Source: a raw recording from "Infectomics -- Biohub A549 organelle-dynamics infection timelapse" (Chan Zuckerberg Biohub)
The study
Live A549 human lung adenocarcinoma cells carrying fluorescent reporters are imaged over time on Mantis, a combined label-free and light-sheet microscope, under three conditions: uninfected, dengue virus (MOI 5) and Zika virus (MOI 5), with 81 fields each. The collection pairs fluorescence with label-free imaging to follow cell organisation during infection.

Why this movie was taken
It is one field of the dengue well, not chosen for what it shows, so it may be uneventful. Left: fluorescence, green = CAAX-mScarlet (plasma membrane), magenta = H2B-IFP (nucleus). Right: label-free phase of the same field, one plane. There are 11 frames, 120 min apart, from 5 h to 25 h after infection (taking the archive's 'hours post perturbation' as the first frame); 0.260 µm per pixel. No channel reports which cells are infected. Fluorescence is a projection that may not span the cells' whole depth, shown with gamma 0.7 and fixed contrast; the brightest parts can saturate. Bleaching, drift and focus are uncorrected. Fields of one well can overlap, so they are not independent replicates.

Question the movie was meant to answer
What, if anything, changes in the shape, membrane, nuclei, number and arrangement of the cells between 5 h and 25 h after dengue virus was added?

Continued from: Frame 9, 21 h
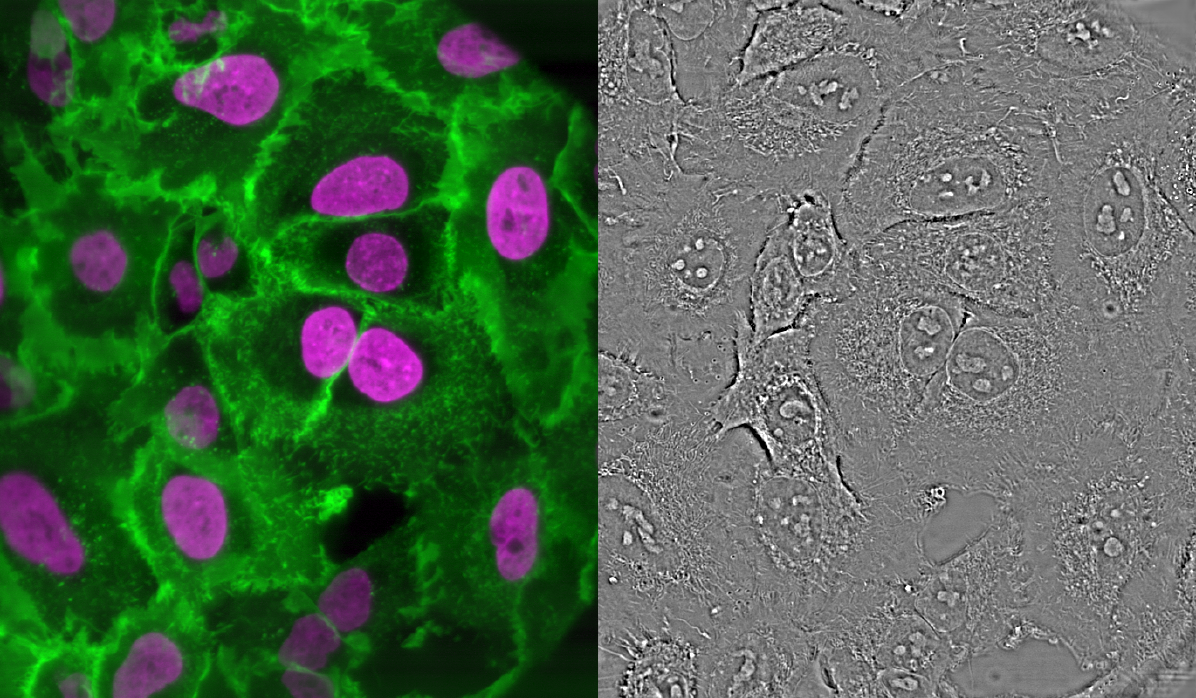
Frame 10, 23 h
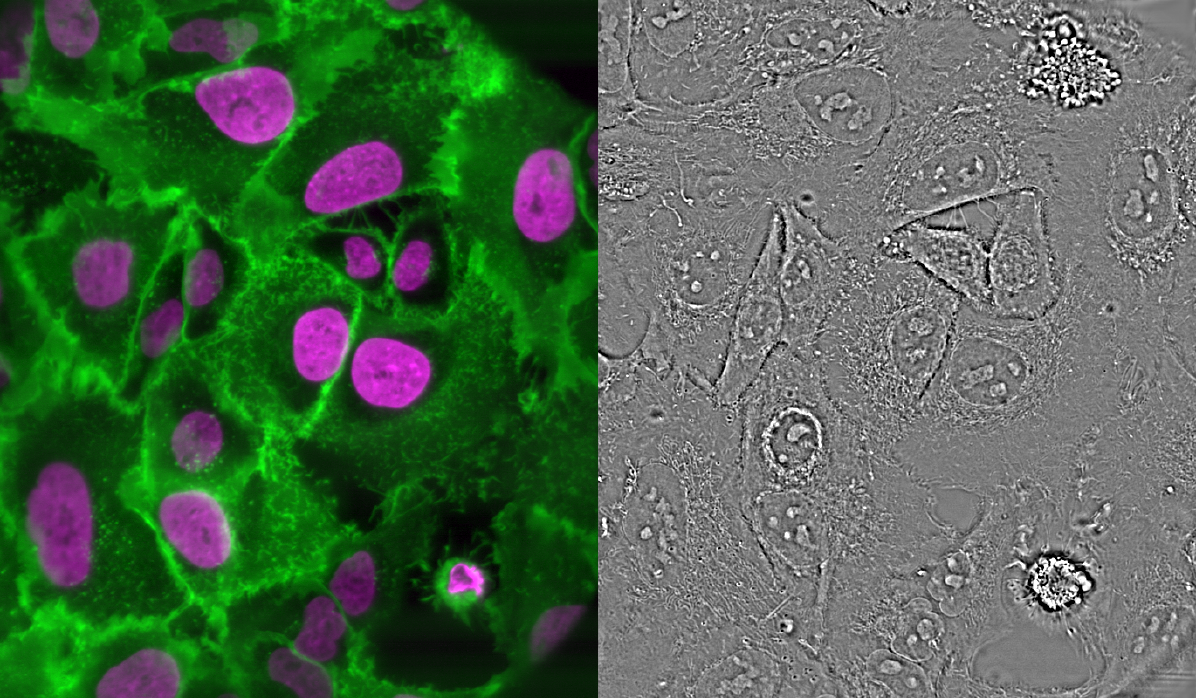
The sheet now shows division and probable death side by side. In the cell at the right of the main gap, which was flat with an intact nucleus at 21 h, H2B has collapsed to about a third of its former area, into an intense, crescent-like mass. Its body is a shrunken, granular sphere fringed with CAAX-rich fibres, and substrate is exposed where it had spread. This fits apoptosis better than mitosis, whose spheres here were smoother. At the upper right, another formerly intact cell is now a cluster of phase-dense blebs with only specks of H2B, so it too has probably died, though its chromatin may lie outside the projection. These are the first convincing signs of death here. In other work dengue stresses the ER of A549 cells by 24 h and has been linked to apoptosis [PMC2045667], but ordinary loss or imaging stress could also explain two deaths.

The small cell above the central pair has divided. Two membrane-separated daughters with smaller nuclei replace it, tethered by CAAX strands across a new hole. Below them, the right central sister's nucleus has come away from the shared membrane. The vesicle-rich cell has respread, arguing against progressive death; its phase-bright perinuclear rim, present since early on, is sharper around a smaller nucleus.

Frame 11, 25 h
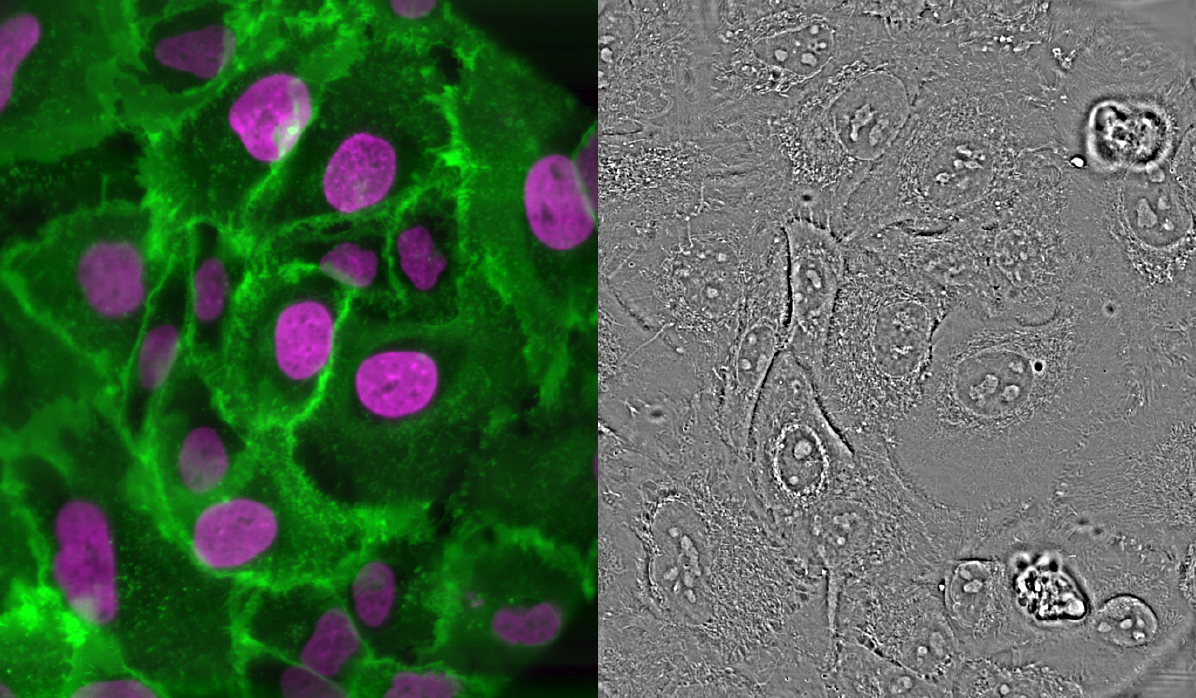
The surviving cells are closing over the places where cells died and divided, so the sheet can still repair itself at 25 h. Beside the main gap, the apoptotic cell persists as a phase-dense body of similar size, but its intense H2B mass and CAAX-rich rim have almost vanished from the fluorescence. Breakdown is possible, but losing both reporters also fits a corpse lifted above the projected depth. A neighbour with an intact nucleus has spread over the exposed substrate, perhaps beneath it. The upper-right blebbed corpse may be the compact body now lying lower down.

The newest daughters have flattened and closed the hole beside them; their nuclei are angular but unfragmented. The earlier pair has separated to about 21 µm but remains narrow. The central sisters' nuclei have moved apart, from about 20 to 27 µm between centres. The vesicle-rich cell has contracted again and kept its granular perinuclear rim. ER remodelling or vesicle accumulation could explain that rim, but neither is shown, and stress remains possible.

Across 20 h, the cells filled open substrate, divided and kept mostly intact nuclei. The two probable deaths are local, with no sheet-wide cytopathic effect, and cannot be assigned to dengue without an infection marker.

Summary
A549 cells fill open substrate by coupling crawling to adhesion: ruffles and lamellae advance, contacts form, and contraction can undo them. They round up for mitosis, then respread. From 5 to 11 h, cells around several gaps extended CAAX-rich protrusions and joined neighbours. From 13 to 17 h, one cell exchanged its ruffle for a lamella, then moved its whole body into the sheet. By 21 h the main gap had nearly closed.

One cell was mitotic at 7 h and had flattened by 9 h. At the bottom of the field one nucleus became two by 15 h, possibly by division, and the cell above it probably divided by 17 h. Another cell rounded at 19 h and left two daughters by 21 h; the small cell above the central pair became two by 23 h. At 23 h there were also two probable deaths, one with collapsed H2B and one blebbed. At 25 h, compact corpses persisted while a neighbour spread beside one and most nuclei stayed intact. The smooth area beneath the right central sister at 25 h is probably thin lamella, since its CAAX signal is well above that of open gaps.

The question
The movie partly answers it. Cells became more crowded and connected, with reversible changes in shape and nuclear indentation; featureless substrate fell from about a fifth of the field to a few percent. Visible nuclei rose from roughly 19 to 23 between 5 and 25 h, but entry, exit and drift contribute, so this is not a growth rate. CAAX continued to mark ruffles, vesicles and contacts. Divisions appear at 7–9, probably 15–17, 19–21 and 21–23 h, and possibly 13–15 h; probable deaths appear by 23 h. No sheet-wide cytopathic effect is visible. Uninfected fields imaged alongside also closed gaps and divided, and their H2B dimmed by a similar factor, so none of these needs dengue; the dimming is probably bleaching. Without an infection marker, one field cannot show whether dengue caused any change.

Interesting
1. The vesicle-rich cell has a beaded phase rim around its nucleus at 25 h. Flaviviruses gather ER into perinuclear replication compartments [PMC10754076], and perinuclear ER signal rises during dengue infection [PMC9640912]; vesicle crowding or contraction could also produce it. The rim was visible by 7 h and sharpened from 21 h as the cell contracted and its nucleus shrank, which weakens a late viral interpretation. It is stronger than around any nucleus measured in three uninfected fields, where weaker rims occur. Confidence is moderate for the rim, low for its cause. Staining for NS3 or double-stranded RNA with an ER marker would test it.

2. Death occurred late, beside surviving and dividing cells. Three uninfected fields showed no comparable blebbed or condensed cell. Of two other dengue fields, one had blebbed bodies at 21 h and vacuole-filled cells at 25 h, the other only a corpse present from the start. This hints at uneven infection, but the numbers are too small to exclude ordinary turnover or imaging stress. I am fairly confident of the H2B-collapsed death, less so of the blebbed one. Caspase and viral-protein reporters, with unilluminated controls, would separate these.

3. The central sisters' nuclei stayed pressed against their shared membrane from 5 to 21 h, then moved apart, about 20 µm between centres at 23 h and 27 µm at 25 h. Persistent sister adhesion or cytoskeletal tethering, later released, is plausible. Separation is clear; mechanism is speculative. E-cadherin and actin imaging, with myosin inhibition or junction ablation, would test it.

